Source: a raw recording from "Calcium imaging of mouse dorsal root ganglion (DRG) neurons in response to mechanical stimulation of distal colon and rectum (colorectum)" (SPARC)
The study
Mouse colorectum, spinal nerves and DRGs from T12 to S1 are kept connected ex vivo in 32–34°C Krebs solution. The colorectum is stimulated by distension, mucosal shear and chemicals to characterize the sensory neurons serving it and map where they lie.

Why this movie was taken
It is one of many recordings surveying ganglia, stimuli and animals; nobody chose it for what it shows. It films the L6 DRG of a female mouse (15.5 weeks, saline group) in widefield. The file name indicates mucosal shear, fluid flow along the colorectal lining (20–30 ml/min in the record); onset times are not recorded. VGLUT2 neurons express GCaMP6f, brighter when calcium rises. Only a small share of the neurons serve the colon. Top: deposited fluorescence, reduced in size. Bottom: aligned field showing local rise over baseline relative to surroundings (black none, white 4%), lightly smoothed; it hides field-wide changes, and focus shifts, movement or debris can light it up. Rings or crescents during shifts are probably dust. 175 frames, given as 0–34.8 s, one kept in 12, so brief events can be missed. Scale is not recorded; the record's pixel size and frame rate do not fit this file.

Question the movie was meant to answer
Do any neurons in this ganglion change calcium during mucosal shear, and if so which, when and for how long?

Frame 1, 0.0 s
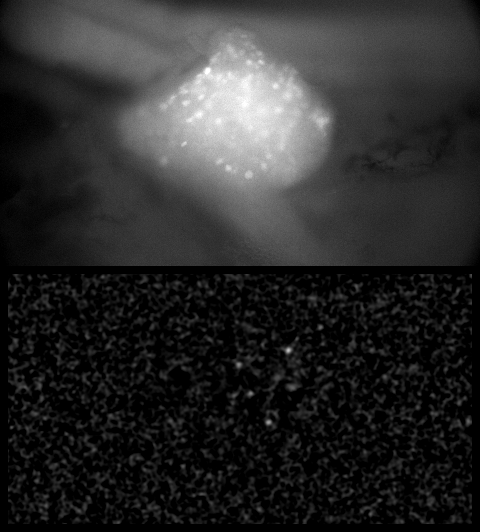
The L6 dorsal root ganglion holds the cell bodies of sensory neurons, each sending one axon branch to the periphery and another to the spinal cord. Its somata appear as bright spots packed within the glowing ganglion, and the pale bands leaving it are probably root and spinal nerve. VGLUT2 marks most glutamatergic sensory neurons, so skin, muscle and visceral afferents are all likely to be labelled, and resting brightness reflects GCaMP6f content, depth and out-of-focus light as well as calcium.

In colonic afferents generally, force on the lining opens mechanosensitive channels in the endings. Spikes travel up the axon and invade the soma, where voltage-gated calcium channels admit calcium; GCaMP6f brightens, then fades as calcium is cleared. Fluid shear tests which somata are driven this way, and few are expected.

The ganglion is mostly quiet, but about four compact, soma-sized spots already stand above baseline within its outline, with fainter patches nearby. These neurons may carry raised calcium from spontaneous firing, handling or shear already under way. A single frame cannot separate these from one another, or from slow fading or a slight focus difference, and nothing yet ties these cells to the colon.

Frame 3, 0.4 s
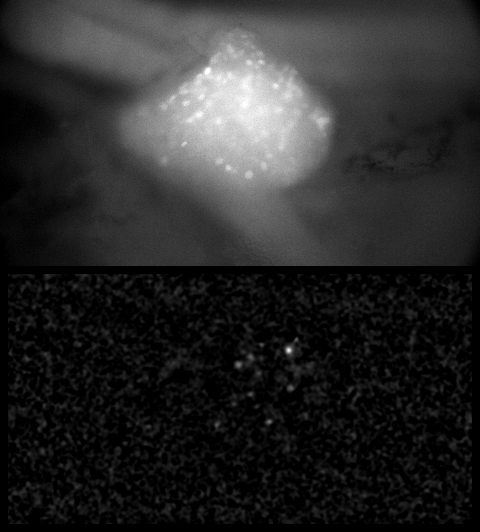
One neuron near the ganglion's edge, on the side away from the lower nerve trunk, keeps its calcium signal above baseline and brightens slightly over 0.4 s. Persistence in the same place makes random camera noise unlikely. A soma can stay bright between spikes because pumps and mitochondria clear calcium over hundreds of milliseconds or longer and GCaMP6f releases it slowly, so this could be either continued firing or the aftermath of an earlier burst.

Two other spots, one toward the lower nerve trunk and one nearer the centre, dim gradually, as clearing calcium would make them, while faint patches strengthen near the central somata. These weaker changes are close to the background flicker and go in both directions, so a small tissue or focus shift could also explain them.

No sharp, synchronous rise marks a shear onset, and the strongest neuron cannot yet be called a colonic afferent.

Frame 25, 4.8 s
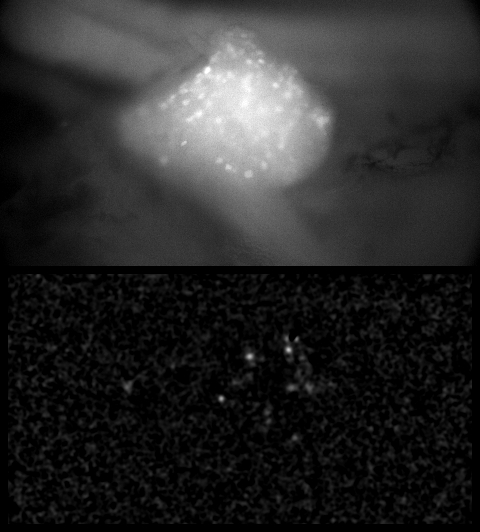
Single neurons now appear to take turns, rather than the ganglion responding together. The neuron near the edge away from the lower trunk is strongest near 2.4 s and has lost only about a quarter of its rise by 4.8 s. In this kind of preparation GCaMP6f usually returns to baseline within 1–2 s [PMC6513768], so continued firing is more likely than I allowed, although slow focus drift would look the same.

A soma deeper in from this one brightens by 1.2–1.8 s and then weakens, and one toward the lower trunk climbs from 0.4 s, peaks at about 1.2 s and is gone by 3.4 s. This rise and slower loss would fit short spike bursts followed by calcium clearance. From 3.6–4.0 s two compact central spots appear and strengthen, probably somata newly invaded by spikes. The patch at the ganglion's tapered margin, present from about 3.2 s, is too wide for one soma.

Between 4.6 and 4.8 s the whole field, tissue and surroundings alike, jumps by about a seventh of a soma's width. Something outside the ganglion moved the preparation, perhaps a flow valve, but no group of neurons lights up with it, and both central spots began brightening before it. Staggered timing still fits spontaneous firing better than a common shear onset.

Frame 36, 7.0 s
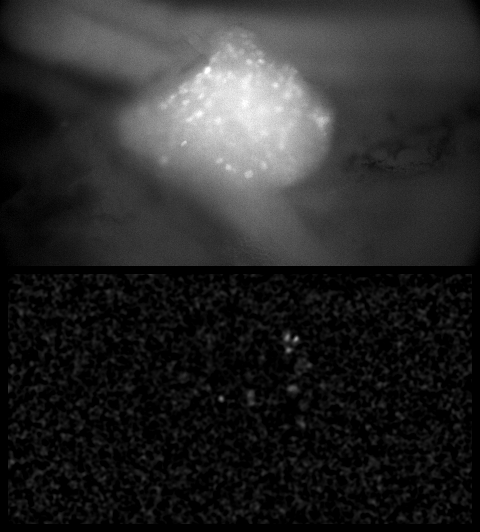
Calcium is returning toward baseline in several neurons, with no new group of cells joining in. Of the two central somata that appeared by 4.8 s, one weakens over about two seconds and is lost by 7.0 s, as expected if a short burst ended and pumps and mitochondria cleared the calcium. The other peaks near 5.2 s and again near 6.4 s and is still raised, slightly dimmer, at 7.0 s, so it probably fired in repeated bursts.

The neuron near the edge, away from the lower trunk, fades slowly but is still above baseline. Two small spots flanking a dark gap strengthen from 6.2 to 7.0 s, about two soma widths further toward the edge. The field has held steady since its jump at 4.8 s, so this neuron cannot have shifted far enough to make them. They look more like a small object moving at the edge, and they do not count against the edge neuron's firing. The patch at the tapered margin also fades, while the weak patches deeper in from the edge neuron wax and wane.

Decays at different times, and no joint rise in the two seconds after the jump, still give no sign of a shared shear response.

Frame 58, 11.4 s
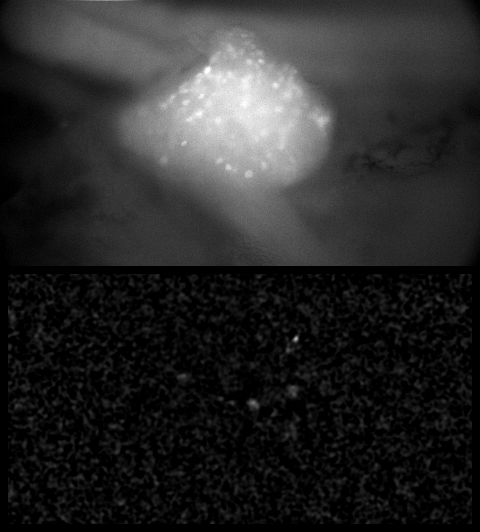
Two neighbouring neurons in the half of the ganglion toward the lower trunk go through the clearest rises and falls so far. The first climbs from about 7.0 s in two steps to a peak near 8.8 s and fades over the next two seconds. The second, just over one soma width away, rises as the first fades, peaks near 10.0 s and is close to baseline by 10.6 s; their overlap makes the signal look broad at 9.8–10.0 s. A stepped climb suits repeated spikes, each admitting calcium before the last load is cleared. In this kind of preparation GCaMP6f resolves single spikes at up to 4 Hz [PMC6513768], so these falls need no movement to explain them, and the field holds steady.

A soma between this pair and the edge neuron peaks at 10.6 s. A central soma on the trunk side, first clearly raised at 7.2 s, peaks again near 9.4 and 10.4 s and is strengthening at 11.4 s. Such handovers suit independent firing better than a shared shear onset.

The edge neuron has faded to near baseline by 10 s. Of the paired spots beyond it, one fades while its partner persists, smaller than a soma and next to a dark patch. That still looks like a displaced speck or rim, separate from the neuron.

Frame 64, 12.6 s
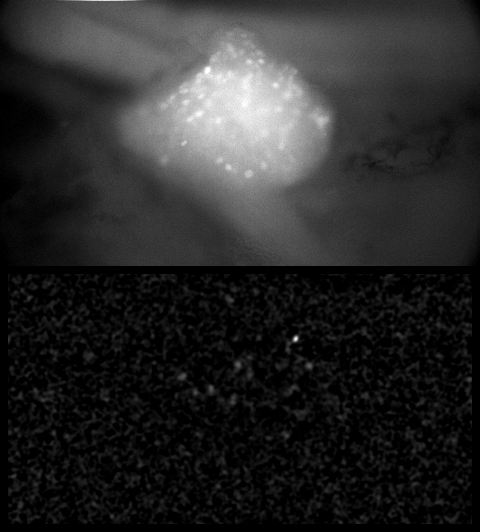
Calcium activity seems to be passing between single neurons again. The trunk-side central soma that strengthened by 11.4 s peaks about 11.6 s and is barely detectable by 12.4 s, a decline over roughly 0.8 s that would suit calcium clearance after a short burst. As it fades, another central soma rises, strong from about 12.0 s. A neuron on the flank opposite the edge spot also builds to about 12.0–12.2 s, then weakens.

The near-coincidence of these two rises could mean shared input from the periphery, but with one cell falling as others rise, independent firing is the simpler reading. Tissue movement is a poor one: the field is steady, and most other bright somata hold constant to within about 1% while these few change by two or three. More faint spots appear by 12.6 s, too briefly to count as responses.

The edge spot stays bright and sharp, with a faint partial ring beside it around 12.2–12.4 s. That favours shifted debris or a bright rim. It lies about two soma widths from the edge neuron that was raised early on, so it does not bear on whether that cell was firing.

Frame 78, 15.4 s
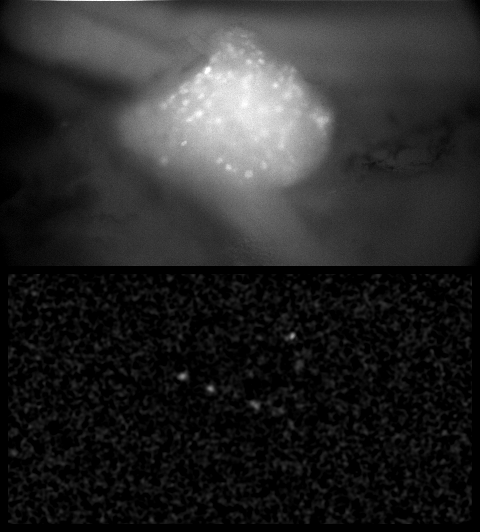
The most convincing activity in this stretch is a train of calcium rises in the trunk-side central soma, the same cell that peaked at 10.4 and 11.6 s. It is barely above baseline at 12.8 s, peaks near 13.4 s, dips at 14.0 s, peaks again near 14.6 s and is still raised, though dimmer, at 15.4 s. Separate peaks on a raised floor suit repeated bursts, each loading calcium before the last load is cleared.

Other central somata that were raised at 12.6–14.0 s fade as this one persists, so single cells still follow their own timing. The neuron on the flank opposite the edge spot peaks at 13.2 s, drops by more than half at 14.0 s and peaks again at 14.6 s. Swings of this speed lie within what GCaMP6f can follow in these somata [PMC6513768], and the neighbouring bright somata do not share them, so rhythmic firing explains them better than wobble. A neuron deeper in from it climbs slowly over the same seconds.

The edge spot splits into two lobes at 14.0–14.4 s and then re-forms slightly displaced. Calcium in a fixed soma should not move, so displaced debris or a bright rim remains the better explanation for that spot.

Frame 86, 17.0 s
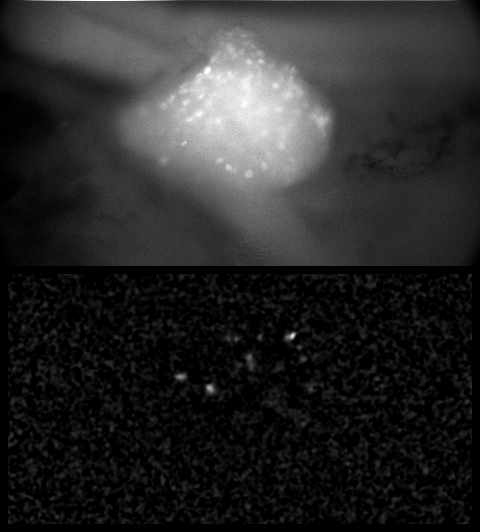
Calcium appears to fall in one neuron while it rises in another, so activity is still passing between single cells. The trunk-side central soma, raised in repeated peaks since 13.2 s, gives a last peak near 15.8 s and drops to near baseline by 16.6 s. A rise lasting about three seconds and ending within a second suits a spike train that stopped, followed by calcium clearance.

A second central soma, further from the trunk and near background at 15.4 s, climbs by 16.0 s, peaks around 16.2–16.4 s and is dimmer and more spread out by 17.0 s. The fast rise and slower fall resemble a short burst reported by GCaMP6f, and the spreading may be a weaker rise in a neighbour. The diffuse patch toward the lower trunk at 16.2–16.4 s is wider than a soma and remains unexplained.

The neuron on the flank opposite the edge spot keeps pulsing, with peaks near 15.6 and 16.8 s, while the one deeper in from it has climbed steadily to its strongest so far, so firing is probably continuing in both. The edge spot brightens but remains doubtful. Nothing yet marks a shared shear onset.

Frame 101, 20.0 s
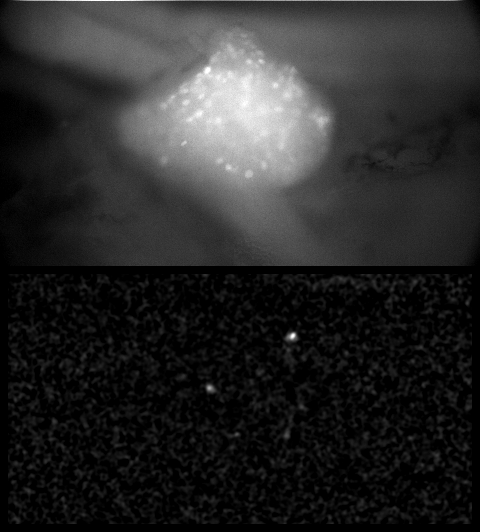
The ganglion is settling in part: by 20.0 s only two compact spots stand out, but several neurons gave brief rises on the way. The neuron on the flank opposite the edge spot peaks at 18.0 s and 19.2 s and is low at 20.0 s, no more than one of the troughs between its pulses, so it has not clearly stopped firing. The one deeper in from it wavers around 18.0–19.0 s but stays raised, the best example of sustained elevation here. A third soma beside it rises sharply at 17.4–17.6 s and fades over about a second, as a short burst would.

The central soma that was fading at 17.0 s strengthens again at 18.4 s, remains visible at 19.0 s and is gone by about 20.0 s, which would fit a second burst. The trunk-side central soma gives one brief peak at 18.0 s. The broad patch toward the lower trunk at 18.4–19.0 s is wider than a soma and cannot be assigned to a cell.

The edge spot changes from an elongated, two-lobed form to a compact one, keeping displacement likely there. With cells rising and falling one by one, there is still no sign of a shared shear response.

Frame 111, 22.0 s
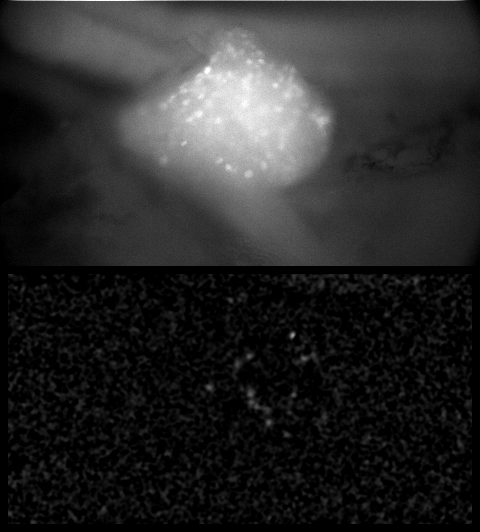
Calcium is rising again in the trunk-side central soma. It is barely raised at 20.0 s, clear by 20.4 s and still raised, with fluctuating strength, at 22.0 s. That would suit low-rate firing, in which each spike admits calcium before the last load is cleared. By 22.0 s it has become part of a curved chain of faint patches running toward the lower trunk. The field is steady at this moment, and the brightest links are places that have each risen alone before, so the chain is more likely a few neighbouring somata raised together than a passing shift. The faint material joining them stays unexplained.

A trunk-side spot wavers between 20.4 and 21.4 s without returning to baseline, as low-rate firing might. The neuron on the flank opposite the edge spot, low at 20.0 s, is up again at 20.8 s, so its pulsing continues. The one deeper in from it dims to about half by 22.0 s, consistent with firing slowing. The edge spot also shrinks and fades.

Several weak signals now coincide, but nothing new starts in all of them together, so this is not a convincing shear response.

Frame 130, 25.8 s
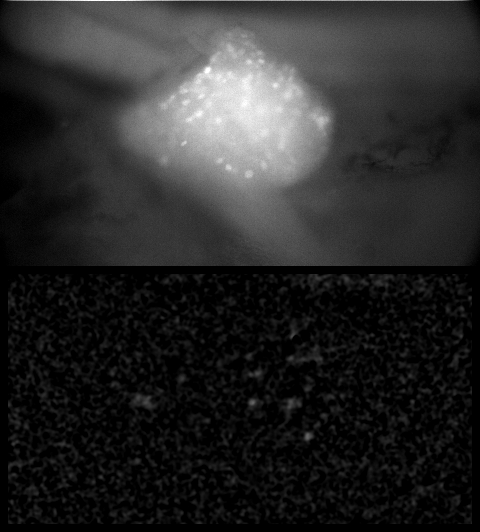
Calcium continues to rise briefly in single neurons, each with its own timing. The trunk-side central soma strengthens to a peak near 22.8 s, then fades until it is barely detectable by 24.6 s. That decline over about two seconds would fit a short burst followed by calcium clearance, and its weak return at 25.8 s could be renewed firing. The curved chain breaks up by 23.2 s as its members fade at different times. The neuron on the flank opposite the edge spot keeps pulsing, with peaks near 22.4, 24.0 and 25.4 s.

A soma-sized spot toward the lower trunk, not raised before in this way, peaks at 24.6 s, falls by about half at 25.2 s and peaks again at 25.8 s. Two short bursts just over a second apart would do this, and with the field steady a wobble is not needed. The broad patches near the edge spot and, by 25.8 s, on the opposite, tapered flank are wider than single somata, so I cannot assign them to cells.

The edge spot goes on fading after 22.0 s, nearly vanishes by 24.0–25.0 s and returns as a thin streak, like a displaced rim. No sustained shared rise marks shear.

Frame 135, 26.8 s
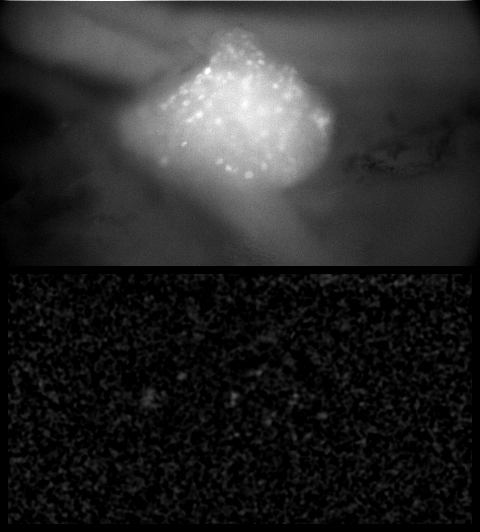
The preparation moves as a whole at the end of this stretch: between 26.6 and 26.8 s tissue and surroundings jump back the way they went at 4.8 s, by a similar small amount. Two other shear recordings of this ganglion each include a like pair of jumps 22 s apart. The jumps therefore probably mark flow starting and stopping, since valves controlled the shear in an earlier study by this kind of method [PMC6513768], though no stimulus record confirms it.

Calcium falls in several raised spots around this time. The trunk-side central soma, up at 25.8–26.4 s, begins to fall just before the jump and is near baseline at 26.8 s. Its repeated peaks since 7.2 s therefore fall within the presumed flow, although it also gave a small rise at 4.0 s, before the first jump. The soma toward the lower trunk that returned by 25.8 s dims more gradually, and the broad patch near the edge spot and the edge streak fade too.

A neighbouring central spot strengthens from 26.4 to 26.8 s instead, and a weak one persists nearer the rounded flank, so the loss is not common to all cells. The tapered-flank patch dims at 26.4 s and partly recovers, still too diffuse for one cell. Nothing here looks like recruitment by shear.

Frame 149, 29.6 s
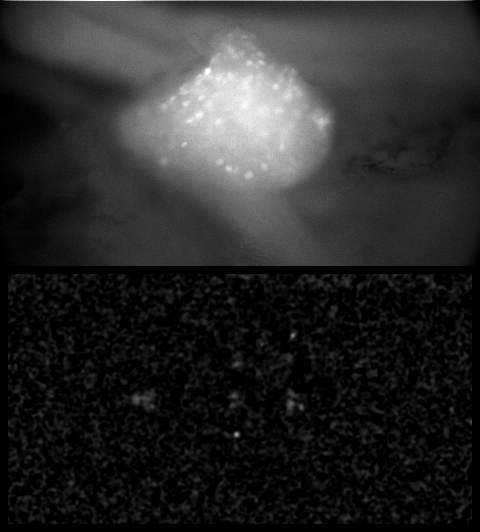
Calcium activity now concentrates in a small group of adjacent spots between the centre and the rounded flank. One is strong from 27.2 to 28.8 s and then fades; a second, beside it, climbs slowly throughout; and a third waxes and wanes until 29.6 s. Separate time courses suit neighbouring somata firing independently more than one bright cell out of place, though a slow climb is also what a creeping focus would give. The field is in fact still creeping after its jump, by less than a tenth of a soma's width.

The neighbouring central spot that rose by 26.8 s stays up to about 28.0 s, as after a short train, and returns at 29.6 s. The soma toward the lower trunk peaks again at 28.8 s.

A sharp spot beside the bright somata at the trunk-side margin is strong at 28.0 s, weaker at 28.8 s and strong again at 29.6 s. The doubtful edge streak follows nearly the same sequence here, but the two have not varied together before. The margin spot sits on the steep rim of a bright soma and first strengthens just after the jump, so part of its signal may be displacement. The tapered-flank patch recovers but remains too broad for one cell.

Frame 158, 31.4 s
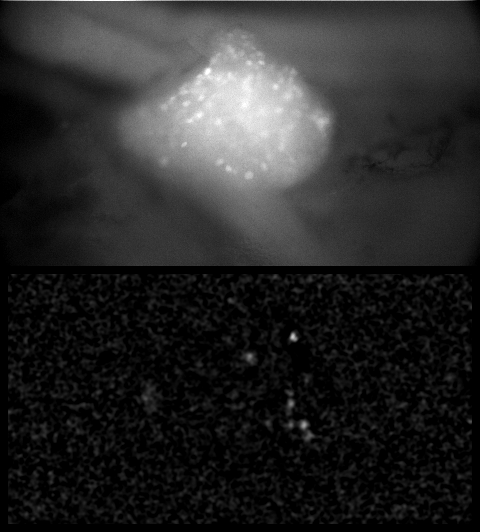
Calcium is building in neighbouring neurons between the centre and the rounded flank. On the trunk side, two spots about one and a half soma widths apart are both raised by 30.0 s. One climbs steadily to 31.2 s while the other peaks near 30.4 s, dips and starts to recover. The stronger signal therefore seems to pass between them, but two separate courses at fixed places suit two somata firing, and both places have been active before. A third small spot joins by 31.2 s.

Of the earlier group nearer the centre, one spot fades by about 30.4 s while its neighbour keeps climbing in place, now over more than four seconds. That is a candidate for prolonged calcium elevation, unless a slow focus change explains so smooth a rise.

A compact central spot emerges by 31.2 s, too recently to judge. The tapered-flank patch brightens briefly around 30.0 s and then fades.

The trunk-side margin spot drops to about half by 30.4 s while the edge spot strengthens, so their earlier matching sequence does not hold. These rises come after the presumed end of flow and start at different times, so shear recruitment remains unsupported.

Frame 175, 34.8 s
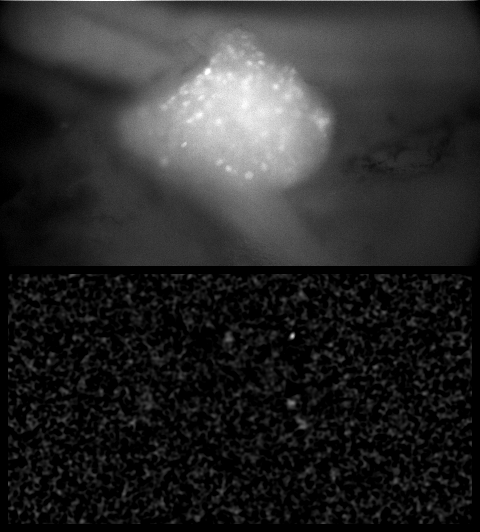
The recording ends with one neuron giving its sharpest calcium rise and another holding the longest plateau. The neuron on the flank opposite the edge spot, quiet around 31–32 s, rises to its strongest within about half a second, peaks near 32.6 s, fades over the next second and gives a smaller peak at 34.0 s. A fast rise and slower fall at one fixed place is what a spike burst reported by GCaMP6f should look like.

The spot between the centre and the rounded flank that has been climbing for several seconds levels off near 32 s and stays compact and in place to 34.8 s. Holding calcium up that long would take repeated spikes, although a lasting focus offset could also hold it there.

A central soma peaks near 32.4 s and fades by 34.2 s, as if a short spike train ended and calcium was cleared, and the trunk-side central soma gives one brief peak at 32.6 s. The two trunk-side spots keep separate courses and stay partly raised. The narrow edge spot persists beside a dark gap, still more like a displaced rim.

Greater noise at 34.8 s makes the last fading less certain. A few neurons probably fired independently, but no shared onset ties any to mucosal shear.

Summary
The L6 ganglion holds sensory somata whose axons carry spikes from the periphery. Spikes invading a soma open calcium channels, GCaMP6f brightens, and the signal fades as pumps and mitochondria clear the calcium. Over 34.8 s no group of neurons brightened together; rises of a few percent came and went at scattered, fixed, soma-sized sites. An edge neuron was raised at 0.0 s and faded over about 10 s. A trunk-side soma peaked at 1.2 s, and two trunk-side neighbours at 8.8 and 10.0 s. A trunk-side central soma peaked repeatedly between 7.2 and 26.4 s. The opposite-flank neuron pulsed from about 12 to 28.6 s and again at 32.6 s, while the neuron deeper in from it was raised from about 12 to 27 s. A spot toward the rounded flank climbed from about 24 s to a plateau. The sites did not rise and fall together, and most other bright somata stayed within about 1%, so independent firing explains most of this better than movement. The whole field jumped slightly at 4.8 and back at 26.8 s and was otherwise nearly steady. Only the narrow edge spot behaves like a displaced object.

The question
The movie answers this partly. A few neurons do change calcium, but none can be tied securely to shear. The two jumps, 22 s apart here and in two other shear recordings of this ganglion, probably mark flow starting and stopping. On that reading the best candidate is the trunk-side central soma, raised for about 60% of the presumed flow, 8% of the time before and 17% after. In one repeat the same site was active from about 6.6 to 28 s, against jumps near 4.5 and 26.6 s. However, it gave a rise at 4.0 s, before the first jump, and in another shear recording and in distension recordings it was active at other times, so it may simply fire irregularly. The neuron deeper in from the opposite flank, raised from about 12 to 27 s, is a weaker candidate because it starts so late. With no recorded onset and no colonic label, spontaneous firing remains possible. A brief or field-wide response could have been missed, since frames were skipped and shared changes are hidden.

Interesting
1. The opposite-flank neuron pulses every 1.2–1.6 s for long stretches and gives the sharpest rise of the movie at 32.6 s. Nearby bright somata do not share the pulses. It is probably a spontaneously active afferent; my confidence is moderate. Full-rate recording before and during blockade of axonal conduction would show whether the spikes arise in the periphery or in the ganglion.

2. The whole preparation jumps at 4.8 s and returns at 26.8 s, debris and nerves included. Valve switching or flow pulling on the tissue is the likely cause. Colonic contraction is less likely if the bath contained nifedipine, as in an earlier study with this kind of preparation [PMC6513768]. I am confident of the jumps, less so of their cause. Recording valve state and colonic pressure alongside the images would settle it.

3. Many distinct somata lie along the ganglion's margins, while the centre glows diffusely. This could reflect the usual peripheral grouping of DRG somata around axons, or simply depth and focus. I am confident of the appearance but not its cause. Clearing the ganglion and imaging it in three dimensions, with neuronal and axonal labels, would decide.

